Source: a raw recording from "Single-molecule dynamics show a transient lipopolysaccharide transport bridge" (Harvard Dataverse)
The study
The authors label one subunit of the machine at a time (LptA, B, C, D or E) and follow single molecules in bacteria (inferred to be live Escherichia coli). By general knowledge, these proteins carry LPS from the inner to the outer membrane.

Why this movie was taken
It is one of many recordings, with and without arabinose, collected to compare LptA behaviour. Cells carry arabinose-inducible LptC(G153R), a mutant with disrupted binding to LptA; the file name indicates induction (concentration unknown). Yellow to white: labelled LptA, a periplasmic subunit (tag and dye unknown). Blue: cell bodies from one inverted phase-contrast still taken about 28 s earlier, repeated in every frame and possibly offset. TIRF lights only the cell side next to the coverslip. The movie shows 150 frames, 0.10 s apart, 0 to 15.2 s of a 41 s recording, with no stimulus recorded. The spot-rich crop is 30.7 µm wide, 0.080 µm per pixel, smoothed and background-subtracted, with fixed contrast and no bleach or drift correction. Spots may vanish by bleaching, blinking or leaving the lit zone; some may be dye on the glass.

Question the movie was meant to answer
How do LptA molecules behave in cells when LptC(G153R) is induced, compared with uninduced controls?

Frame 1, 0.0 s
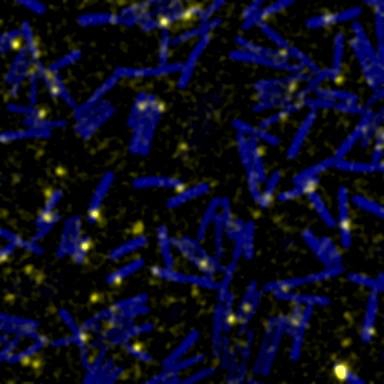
These rod-shaped bacteria, inferred to be *E. coli*, keep a barrier of LPS on their surface. In other work, the ATPase LptB, with LptF and LptG, pulls LPS from the inner membrane and passes it to LptC. LptA then bridges the periplasm as a β-jellyroll slide, delivering LPS to LptD and LptE in the outer membrane. LptC(G153R) binds LptA poorly, so once induced it probably competes with any normal LptC for places in the machine and leaves bridges incomplete. The test is motion: LptA docked in a bridge should be held nearly still, whereas released LptA should roam the periplasm, perhaps too fast to form a sharp spot.

At the start, labelled LptA is sparse. Many cells show no distinct spot, while others carry one or two compact ones, several near a pole or along the cell edge. Such compactness suggests that some LptA moves little during an exposure, so it may still be held despite the mutant, though one frame cannot establish binding. Faint haze over some cells could be mobile or out-of-focus LptA, or background. Similar spots lie between cells, probably dye on the glass, so a spot overlapping a cell is not certainly LptA. The exceptionally bright one at a cell end may contain several fluorophores.

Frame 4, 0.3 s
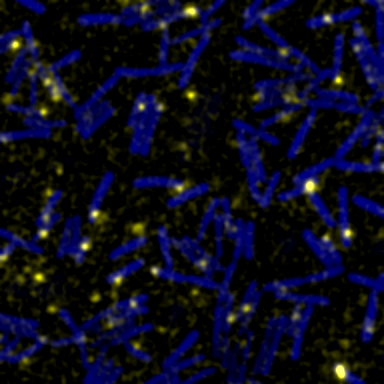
Some LptA behaves as if it is held in place even though LptC(G153R) is probably present. The spots at the pole of the isolated rod and at one end of the small cell cluster stay put through all four exposures. In other work, free periplasmic proteins cover up to about a micrometre in 0.1 s, so these molecules are probably attached to something slow, such as a remaining bridge, LptD or the mutant LptC itself. Four frames cannot tell these apart, or exclude aggregates or dye stuck beneath a cell.

Other cells show turnover. One rod loses its spot within 0.1 s, and a spot appears about 0.7 µm away, nearer its pole, at 0.3 s. LptA may have detached, roamed and been recaptured, or two molecules may have blinked. Spots between cells also appear and fade, so disappearance alone does not show that LptA unbound.

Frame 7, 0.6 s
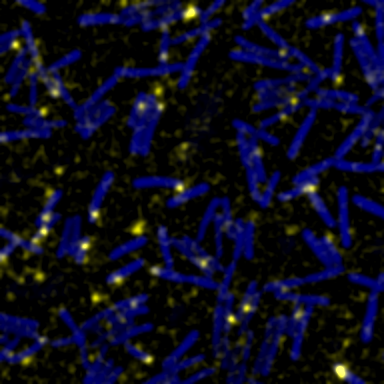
Some LptA still stays in place: the molecule near the pole of the isolated rod has now stayed within about a spot width for seven exposures. A lone inner-membrane protein often covers roughly half a micrometre in this time, so its stillness leans toward a hold on something slower, such as a bridge or the outer-membrane LptD. Confinement at the pole, or stuck dye, could look the same.

Elsewhere signals end in different ways. One rod's sharp LptA spot dims at 0.4 s and is almost gone at 0.5 s, with no clear successor in that cell, so bleaching or release into fast periplasmic diffusion would both fit. The bright spot where several cells meet drops sharply at 0.5 s but persists, as expected if it held several fluorophores and some went dark or left. In another rod, a spot appears mid-cell at 0.5 s and remains at 0.6 s, perhaps newly captured LptA or a recovered blinker. Spots off the cells turn over too, so none of these losses measures unbinding.

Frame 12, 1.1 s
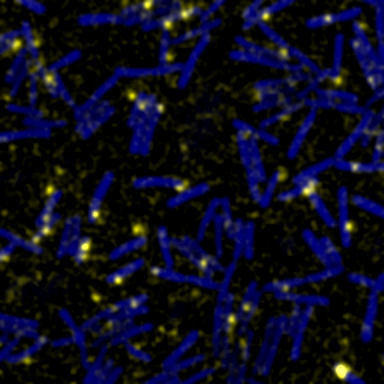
Long-held LptA now sits alongside apparent new arrivals. The molecule at the pole of the isolated rod has barely shifted over about 1.1 s, and two others in the tight cell pack also stay in place, favouring attachment to slow partners over free periplasmic LptA. However, a spot between cells is just as steady, so stuck dye remains a rival.

One long rod gains a mid-cell spot by 0.8 s and a second rod one along its edge, and both persist through 1.1 s. These may be LptA slowing from unresolved diffusion onto a binding site, or fluorophores recovering; no approach is visible.

At the ends of the packed cells, a spot shifts about 2 µm between 0.7 and 0.9 s, then stops. That speed suits free periplasmic LptA, but the path crosses several cell ends, slightly outside their outlines. One molecule confined to one periplasm is therefore unlikely; separate blinking molecules, or loose dye or a shed membrane vesicle, fit better.

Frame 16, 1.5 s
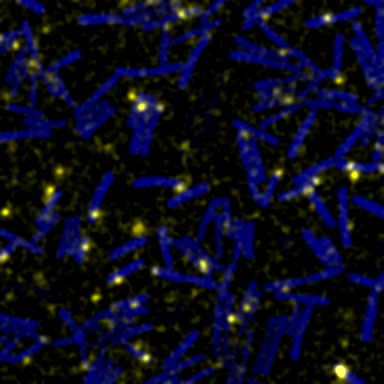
LptA signals are now ending faster in some cells than in others, while the best-held molecules persist. Two small touching rods carry three spots at 1.1 s; one is lost by 1.3 s and the others are gone or very faint by 1.4 s, with little shift before they fade. That fits bleaching in place, though LptA released from a bridge would also drop from view once it roamed faster than an exposure can follow. In a separate rod, an edge spot stays put through 1.4 s and falls to a faint trace at 1.5 s, an abrupt end typical of a single fluorophore.

LptA at the pole of the isolated rod has now stayed for about 1.5 s, dimming at 1.2 s and recovering in place, so dimming alone does not mean release. Near one end of a short rod, a spot strengthens at 1.4 s and stays at 1.5 s, possibly captured LptA. Some off-cell spots are equally durable, so persistence still does not prove docking.

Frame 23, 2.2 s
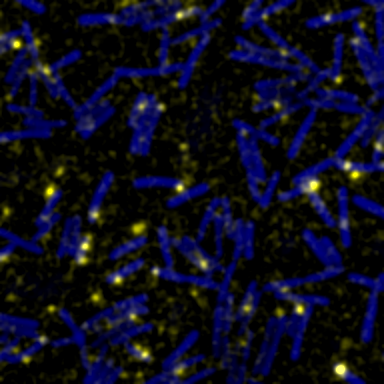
Some LptA now seems to be mobile but slow, between docked and freely roaming. One rod's edge signal, only a trace at 1.5 and 1.6 s, is sharp again at 1.7 s in the same place. Its apparent end was therefore a blink or a brief exit from view, not the bleaching of a lone fluorophore. It then shifts about 0.3 µm toward the cell's midline by 2.0 s and stays nearby. LptA carried by a drifting membrane partner, perhaps LptC, would move this slowly, although a second molecule lighting up nearby would look similar.

Where two rods meet, a blurred LptA signal strengthens in place from about 1.8 s and becomes compact at 2.2 s, possibly LptA settling onto a site. Where several other cells meet, the signal jumps between 1.8 and 2.0 s, so additional fluorophores probably arrived or recovered; which cell holds them is unclear.

LptA at the isolated rod's pole remains in place after about 2.2 s, while a short rod's tip loses its spot by 2.1 s. Held and transient LptA therefore still coexist.

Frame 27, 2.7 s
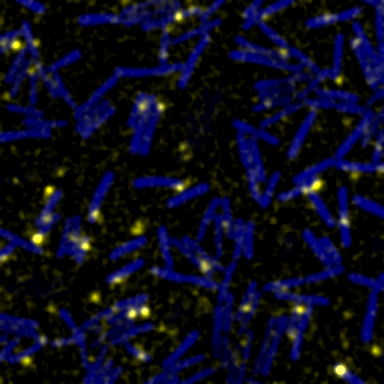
LptA signals keep switching between compact and dispersed states, as expected if some molecules are held only briefly, though blinking could do the same. In the upper of the two small touching rods, a hazy signal condenses at 2.4 s and has loosened again by 2.7 s, perhaps LptA pausing at a weak site and then moving on. A much brighter signal at the far end of this pair is strong at 2.4 s and stays put, so newly arrived or recovered LptA may be held there, possibly as more than one molecule.

In the packed cells, a second spot appears about 1 µm from an existing one by 2.6 s. Both are bright at 2.7 s, so these are two signals rather than one LptA hopping. In the nearby cluster, one edge spot peaks at 2.3 s, smears and is gone by 2.7 s while its neighbour remains, consistent with release or bleaching.

An off-cell spot also appears at 2.4 s and persists, so arrival followed by stillness does not prove docking.

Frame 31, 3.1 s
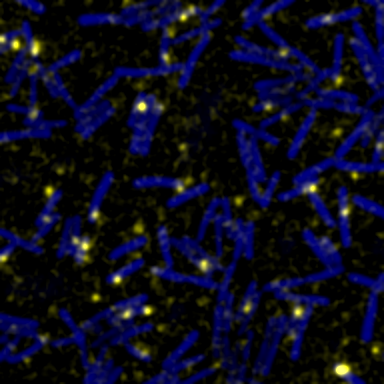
Some LptA now moves slowly while other molecules stay held. In the packed cells, the two neighbouring signals part: their gap widens from about 1.0 to 1.6 µm between 2.8 and 3.1 s, mostly because the inner one creeps about 0.4 µm away. That is slow for free periplasmic LptA, so it is probably riding a drifting membrane partner, perhaps LptC, although overlapping blinkers could mimic the shift. In a short rod, a signal drawn out along one end at 2.7 s turns compact at 2.8 s and stays, as if LptA had settled there.

At the far end of the small touching rods, the bright signal collapses by 2.8 s, partly recovers in place at 3.0 s and is gone at 3.1 s. The haze in the upper rod also vanishes and returns at the same site, which weakens my reading that LptA paused there and moved on; blinking, or repeated visits to one site, fits better. The molecule at the isolated rod's pole still holds, now for about 3.1 s.

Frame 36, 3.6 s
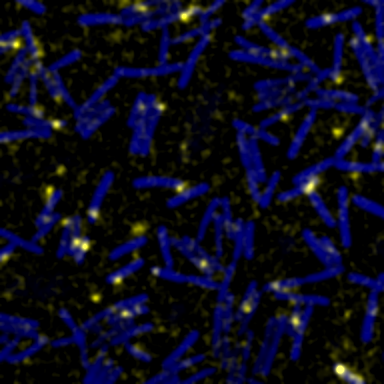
Several long-held LptA signals weaken or end in this interval, while others remain. In the tight cell pack, the brightest signal holds its place through 3.4 s, weakens at 3.5 s and is almost gone at 3.6 s, while its dimmer neighbour stays. In the other packed cells, the outer signal, nearer the cell ends, drops to a trace at 3.4 s. Bleaching in place or release into fast periplasmic motion fits both. The inner signal, the one that had crept away, comes back about 0.4 µm at 3.3 s and outlasts it. Its motion therefore reverses, as expected for LptA diffusing with a membrane partner rather than being carried one way. LptA at the isolated rod's pole has now held for about 3.6 s.

One rod offers a better candidate for LptA changing state: its compact signal stretches at 3.2 s, dims by 3.3 s, and sharpens at 3.6 s about 0.7 µm farther along the cell. It stays faintly visible in between, so LptA may have loosened and moved in steps before being held again, though blinking neighbours could look the same.

The exceptionally bright signal at a cell end narrows, and by 3.6 s signal also extends along that rod. Some LptA may be spreading from the pole, but a second molecule is equally possible.

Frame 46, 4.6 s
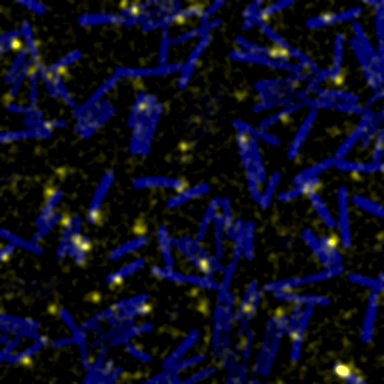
LptA keeps exchanging between visible, held states and dark or unresolved ones, while a subset stays put. The molecule at the isolated rod's pole has now held for about 4.6 s. In the tight cell pack, the bright signal that nearly vanished at 3.6 s is back in the same place at 3.7 to 3.8 s, whereas its dimmer neighbour, held since the start, drops out at 3.9 s and stays dark. In the small cluster, one of two adjacent signals vanishes at 4.1 s and is back by 4.3 s beside a steady neighbour. Blinking of held LptA explains these returns more simply than unbinding and recapture, and it warns against counting each loss as release.

The rod whose LptA had moved 0.7 µm gives the best candidate for travel between sites. Its LptA stays near the new site through 3.9 s, blurs at 4.0 s, appears about 0.9 µm farther the same way at 4.1 s and is there again, dimmer, at 4.6 s. That adds up to about 1.8 µm along one cell in a second, in bursts between pauses. One LptA alternately held and loosened would do this, as would successive molecules lighting up.

Other visits are brief. A long rod's tip signal peaks at 3.9 s and is lost by 4.3 s; the pair of short rods shows a signal at 3.8 to 3.9 s that is gone by 4.1 s. The extension from the exceptionally bright cell end largely fades by 4.6 s, so I see no sustained spread from that pole.

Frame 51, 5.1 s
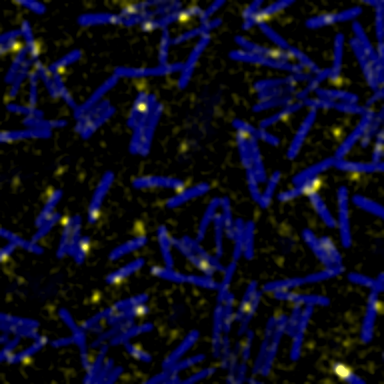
LptA again shows held, slowly moving and disappearing behaviours side by side. In the packed cells, one molecule near a cell end shifts about 0.4 µm inward in small steps between 4.8 and 5.1 s, dimming at 5.0 s and sharpening again. That is slower than free periplasmic travel, so it is probably tethered to a mobile membrane partner, although overlapping blinkers could imitate it.

In the tight cell pack, a soft LptA signal becomes compact and strong by 4.9 s and stays through 5.1 s, either more firmly held or joined by a second fluorophore. The reverse appears in the pair of short rods, where a bright signal fluctuates from 4.6 s, then spreads into haze by 5.1 s, perhaps LptA loosening from its site.

In the small cluster, one of two adjacent signals fades by 4.9 s while its neighbour persists, so this loss is local, fitting bleaching, blinking or release. LptA at the isolated rod's pole has held for about 5.1 s, far outlasting many neighbours.

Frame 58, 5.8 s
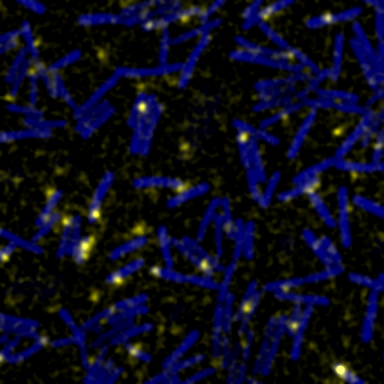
LptA at some sites flickers without moving, while at others it disappears for the rest of the interval. In the tight cell pack, the strong signal dims at 5.5 s, falls to less than half at 5.7 s and returns to the same place at 5.8 s. One held molecule blinking explains this more simply than release and exact recapture. By contrast, the LptA that had crept inward in the packed cells is still sharp at 5.4 s, is gone at 5.5 s and does not return by 5.8 s. So abrupt an end suits a single fluorophore bleaching, or one LptA leaving its slow partner for fast periplasmic diffusion.

In the small cluster, a second signal joins the steady one at 5.5 s, and by 5.8 s signal also reaches along the cell. Because the first stays bright, additional LptA lighting up or arriving fits better than one molecule spreading, though part lies outside the cell outline and could be dye.

LptA at the isolated rod's pole has now held for about 5.8 s.

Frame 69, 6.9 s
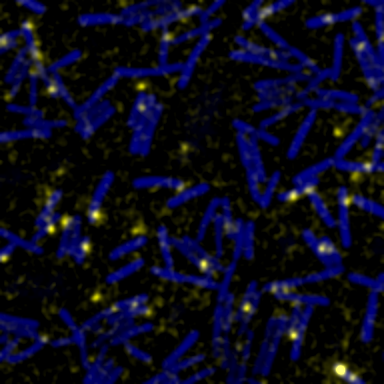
Some longer-held LptA has now gone dark. In a short rod lying beside a parallel neighbour, LptA stays near one end through 6.5 s, fades at 6.7 s and is gone by 6.9 s without a visible excursion. That fits bleaching, or release into fast periplasmic motion. In the tight cell pack, the strong LptA signal drops by 6.0 s to a fainter one that stays in place. In the small cluster, the extended signal resolves into two at 6.2 s and then one, supporting my reading that a second molecule had joined it.

Where several cells meet, a second LptA signal appears at 6.3 s along one rod, about 0.9 µm from the first, while the first remains. It sharpens and then strays only about 0.3 µm, ending about 1.3 µm from its neighbour at 6.9 s. Both are visible together, so a newly captured or newly lit LptA fits better than one molecule travelling along the rod.

The isolated rod's polar LptA dims at 6.3 s but recovers in place, having now held for about 6.9 s.

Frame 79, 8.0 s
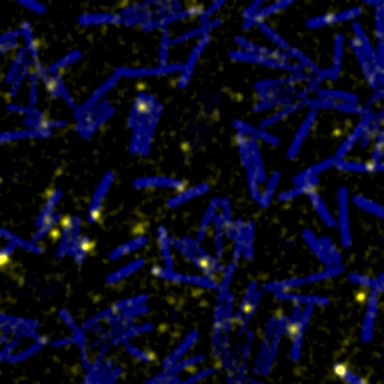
LptA shows local losses and two returns, while several molecules stay held. Where several cells meet, one of two neighbouring signals weakens and is gone by 7.4 s without visible travel; the other remains as a fluctuating haze. The bright signal in the pair of short rods lasts through 7.7 s, then disappears by 7.8 s. Bleaching or release into fast periplasmic motion fits both.

One rod's compact LptA signal blurs and fades by 7.2 s, then returns at 7.7 s about 0.5 µm along the cell. LptA may have loosened and been recaptured nearby, though a second fluorophore could light up there. A long rod's tip, lit until 5.9 s and then dark for about a second, lights again in the same place at 7.0 s and keeps its signal through 8.0 s. Blinking of held LptA explains that more simply than a new arrival, although a favoured site could refill.

The isolated rod's polar LptA has held for about 8.0 s. Yet off-cell spots also fade and appear, including a bright one at 7.8 s, so neither arrival nor loss by itself reports docking.

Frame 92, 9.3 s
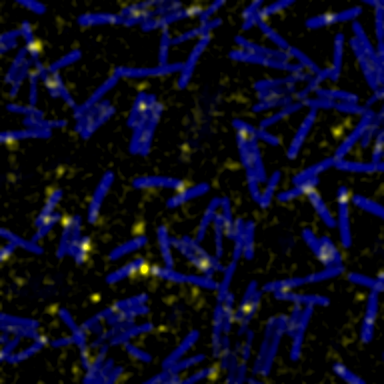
The longest-followed LptA has now dropped out of view. The molecule at the isolated rod's pole holds through 9.1 s, then falls in a single frame to a faint trace at 9.2 s, with no visible excursion. One abrupt step suits a single fluorophore bleaching or blinking, though release into fast periplasmic motion would look the same, so 9.1 s is only a lower limit on how long it was held. Its position had scattered by only about 0.04 µm, no more than that of a steady spot between cells, so stuck dye remains a rival to docking.

The exceptionally bright signal at another cell end collapses between 8.6 and 8.9 s, leaving a faint residue. Its centre was too bright for the display, which hides steps. Judged from its edges, it had already fallen from roughly four times the isolated rod's signal to about twice before this collapse, so several fluorophores going dark in turn still fits.

Other LptA appears as these signals end. One rod's tip shows a spot at 8.9 s, none at 9.0 and 9.1 s, and one about 0.4 µm nearer the tip at 9.3 s, perhaps LptA recaptured or a second molecule. A pair of short rods shows a broad haze at 9.3 s, possibly mobile LptA. In a separate rod, weak signals at 8.6 and 9.1 s precede a much brighter one beside the tip at 9.3 s; the brightness change suggests another fluorophore or dye rather than one LptA travelling.

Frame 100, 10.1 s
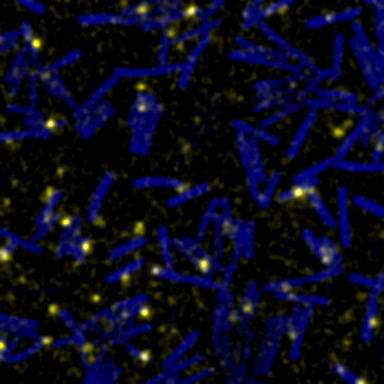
LptA again splits into sites where it stays and visits that end quickly. The brilliant signal beside one rod's tip lasts through 9.4 s and is gone by 9.6 s, while the signal on the neighbouring rod's end stays put. They are therefore separate emitters, and the bright one was probably a passing fluorophore or dye, not LptA stably docked in a bridge.

Where several cells meet, weak LptA signal strengthens from 9.7 s, becomes compact, stretches at 10.0 s and ends brightest about 0.8 µm away. LptA may have drifted with a slow membrane partner, but a second molecule lighting up nearby fits as well.

In the pair of short rods, LptA sharpens at 9.4 and 10.0 s, each time loosening again, which suggests brief holds at one site or blinking over mobile LptA. One packed rod's end gains LptA at 9.8 s that dims, then returns in place. The small cluster's edge signal holds throughout, so some apparent attachment persists.

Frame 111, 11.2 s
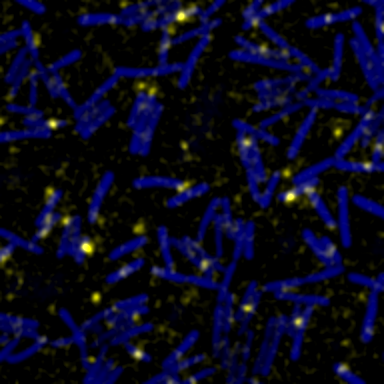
LptA is now switching between compact and spread states within single cells, which suits brief holds between bouts of faster motion. In one short rod, its haze tightens to a spot at 11.0 s, then stretches along the cell by 11.2 s. In the two small touching rods, LptA is compact at 10.5 and 10.6 s, sits about 1.4 µm away at 10.8 s, and is drawn out between those sites by 11.0 s. Periplasmic travel is fast enough for this, but a second blinking molecule or a crossing of cell outlines cannot be excluded.

In the small cluster, a second signal peaks at 10.8 s about 1 µm from the held one and is gone by 11.0 s. The first stays bright, so they are separate emitters. At one end of a block of parallel rods, LptA holds through 11.0 s, then drops out by 11.2 s in place, by bleaching, blinking or release. Another rod gains LptA near its end from 10.8 s that persists, perhaps newly held.

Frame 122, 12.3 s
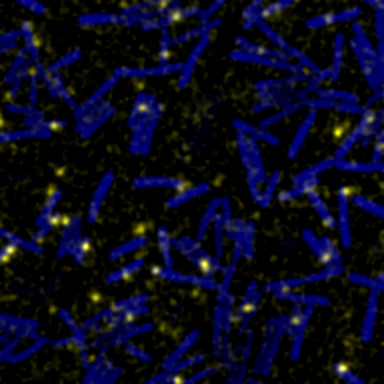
Several LptA sites go dark and light again in place, so short gaps often look like blinking of held molecules. At one end of the block of parallel rods, signal returns at 11.6 s to the site lost at 11.2 s, weakens, and is strong again at 12.1 s, so that loss was not bleaching of a lone fluorophore. The exceptionally bright cell end, almost dark after its collapse, also lights up strongly again in place at 12.2 s, so some of its labelled LptA had not bleached or new LptA has taken the same site.

The short rod whose LptA had stretched along the cell shows it nearer one end at 11.4 s and nothing distinct at 11.6 s. LptA is back near that end from 11.8 to 12.1 s, then about 0.4 µm toward mid-cell at 12.3 s. Recapture at a favoured site, or blinking on a slowly drifting partner, both fit.

The small cluster's edge signal stays brilliant through 12.1 s, then drops sharply in place without vanishing, suggesting several fluorophores. Where several cells meet, a bright signal is gone by 11.6 s. Where two rods cross, a second signal appears at 11.9 s about 0.7 µm along one rod from a steady one and stays to 12.3 s, perhaps newly held LptA.

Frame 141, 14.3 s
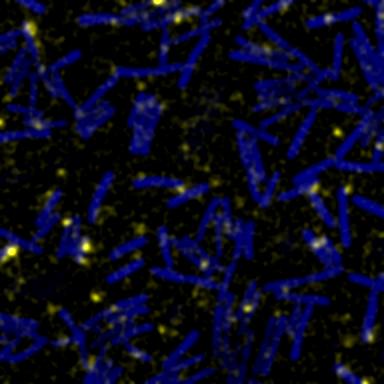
LptA still divides between lasting holds and shorter stays, and one molecule now moves slowly in clear view. In the short rod, the LptA that had left its end creeps on past mid-cell, about 0.8 µm between 12.3 and 12.9 s, brightening on the way, and is gone at 13.0 s. Free periplasmic LptA would blur at 0.1 s per exposure, so this one was probably attached to a mobile membrane partner before it bleached or came loose.

In the pair of short rods, signal is brilliant at 13.3 s, weaker at 13.7 s and brilliant again at 14.0 s, then dimmer and about 0.8 µm away at 14.3 s. A second, weaker signal lies near that new position from 13.8 s while the first still shines, so two emitters explain the shift better than one LptA moving.

In the two small touching rods, the compact signal spreads into haze by 12.6 s, sharpens again at 13.8 s with a second spot at the far end, and fades by 14.3 s; brief holds and blinking both fit. The long rod's tip loses its LptA in place by 14.0 s. At the block of parallel rods the main site flickers and weakens by 14.3 s, while its neighbour, dark since 3.9 s, shines weakly again from 13.7 s, so even a ten-second loss need not be final.

The small cluster's edge signal persists, with a second about 1 µm away at 14.0 and 14.3 s. Off-cell spots last equally long, so persistence alone cannot establish bridges despite LptC(G153R).

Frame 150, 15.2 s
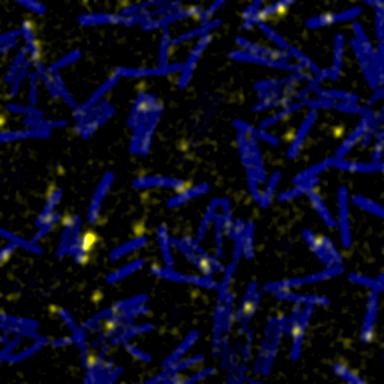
LptA ends the movie much as it began, with some molecules held, others briefly visible and blinking throughout, but with about a third fewer bright spots than at the start, so bleaching probably outpaces recovery. One rod gains LptA by 14.5 s that edges about 0.3 µm along the cell by 14.8 s, is not distinct at 14.9 and 15.0 s, then reappears by 15.2 s about 0.5 µm farther the same way. Slow carriage with a brief loosening fits that better than a held molecule blinking, although a second emitter could take over. A long rod's tip, dark since 14.0 s, lights again in place at 14.8 s, which does look like blinking.

In the pair of short rods, haze gives way by 14.9 s to two compact signals about 2 µm apart, so at least two emitters are present, again explaining the earlier apparent shift.

Where two rods cross, bright LptA signal dims and spreads along the cell from 14.7 s and is lost by 15.1 s, consistent with loosening or several fluorophores going dark. The small cluster's signal fades, then flares at 15.2 s, so it probably holds several emitters.

Persistent LptA despite probable LptC(G153R) suggests some attachment survives, but only comparison with uninduced controls can show whether the mutant reduced it.

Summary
In other work, LptA links LptC at the inner membrane to LptD at the outer membrane, making the bridge along which LPS crosses the periplasm (PMC8727689). LptC(G153R) should weaken the LptC end, leaving LptA incompletely docked. Over 15.2 s, sparse labelled LptA showed three overlapping behaviours. Some stayed in place: the isolated rod's polar signal held until 9.1 s, scattering by only about 0.04 µm, then vanished in one step, while sites in several other cells carry signal for most of the movie. Some shifted slowly, about 0.3 to 0.8 µm over a few tenths of a second (1.7–2.0, 2.8–3.1, 4.8–5.1 and 12.3–12.9 s), as expected if LptA rides a membrane partner. Other signals were brief, hazy or reappeared elsewhere in the cell (3.9–4.1, 10.6–11.0 s), suggesting release and recapture, though blinking neighbours could mimic this. Many signals went dark and returned in place (4.1–4.3, 5.7–5.8, 5.9–7.0 s), so the movie shows turnover of visible LptA, not unbinding rates. Bright spots fell by about a third, without correction for bleaching.

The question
Partly. With LptC(G153R) probably induced, LptA is mixed: some is stationary for seconds, some probably moves slowly, and some probably roams too fast to form a spot. Of the spots on cells that lasted at least eight detections, about 39 to 47% kept within 0.15 µm over 0.5 s, depending on how they were detected and linked, against 77 to 88% of spots off cells. In one uninduced control with outlines, 50 to 72% of on-cell spots were that still. Counting all spots, four induced recordings were less stationary than both uninduced ones under every setting tried, including the pair sharing a date in the file name (43–65% induced, 85–93% uninduced). This direction fits a mutant that loosens LptA, but it rests on two controls, different days and densities, and crops without outlines where dye on the glass cannot be excluded. The remaining stationary signals argue against complete loss of attachment, but do not identify the partner, which could be normal LptC, the mutant, LptD or an aggregate. Spots were four to five times denser on cells than off them, so if dye is spread evenly roughly a fifth to a quarter of the on-cell spots could be dye. More matched controls, tracked and corrected for bleaching, are needed.

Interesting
1. Slowly moving LptA. One rod's LptA covered about 1.8 µm between 3.1 and 4.1 s in bursts, and a short rod's moved steadily past mid-cell around 12.5 s. These speeds lie between docked and free, so LptA may remain on LptC without completing a bridge; in other work, inner-membrane proteins generally diffuse freely until tied to clustered outer-membrane proteins, which restrict them (PMC5852019). Confidence is low to moderate, because few events were followed. Two-colour tracking with LptC or LptD would show which partner moves with it.

2. Repeatedly occupied sites. The small cluster's edge carries signal throughout and flares at 15.2 s; the exceptionally bright pole fell in steps, collapsed by 8.9 s and relit in place at 12.2 s. LptA could oligomerise, gather where machines cluster, or aggregate. Confidence is moderate for several emitters and low for the cause; part of the cluster's signal lies outside the cell outline. Step-bleaching counts below saturation and imaging of fixed cells would help.

3. Holding near poles. The isolated rod keeps LptA at its pole for about 9 s, and other cells also carry signals near their ends. Polar machines may turn over slowly: in other work, the efflux pump AcrB collects at old poles through its outer-membrane partner TolC (PMC5852019). Surplus protein or stuck dye could also sit there, since an off-cell spot was just as still for longer. Confidence is low, as no spatial statistics were made. Mapping positions along many cells, with an aggregate marker and uninduced controls, would test it.

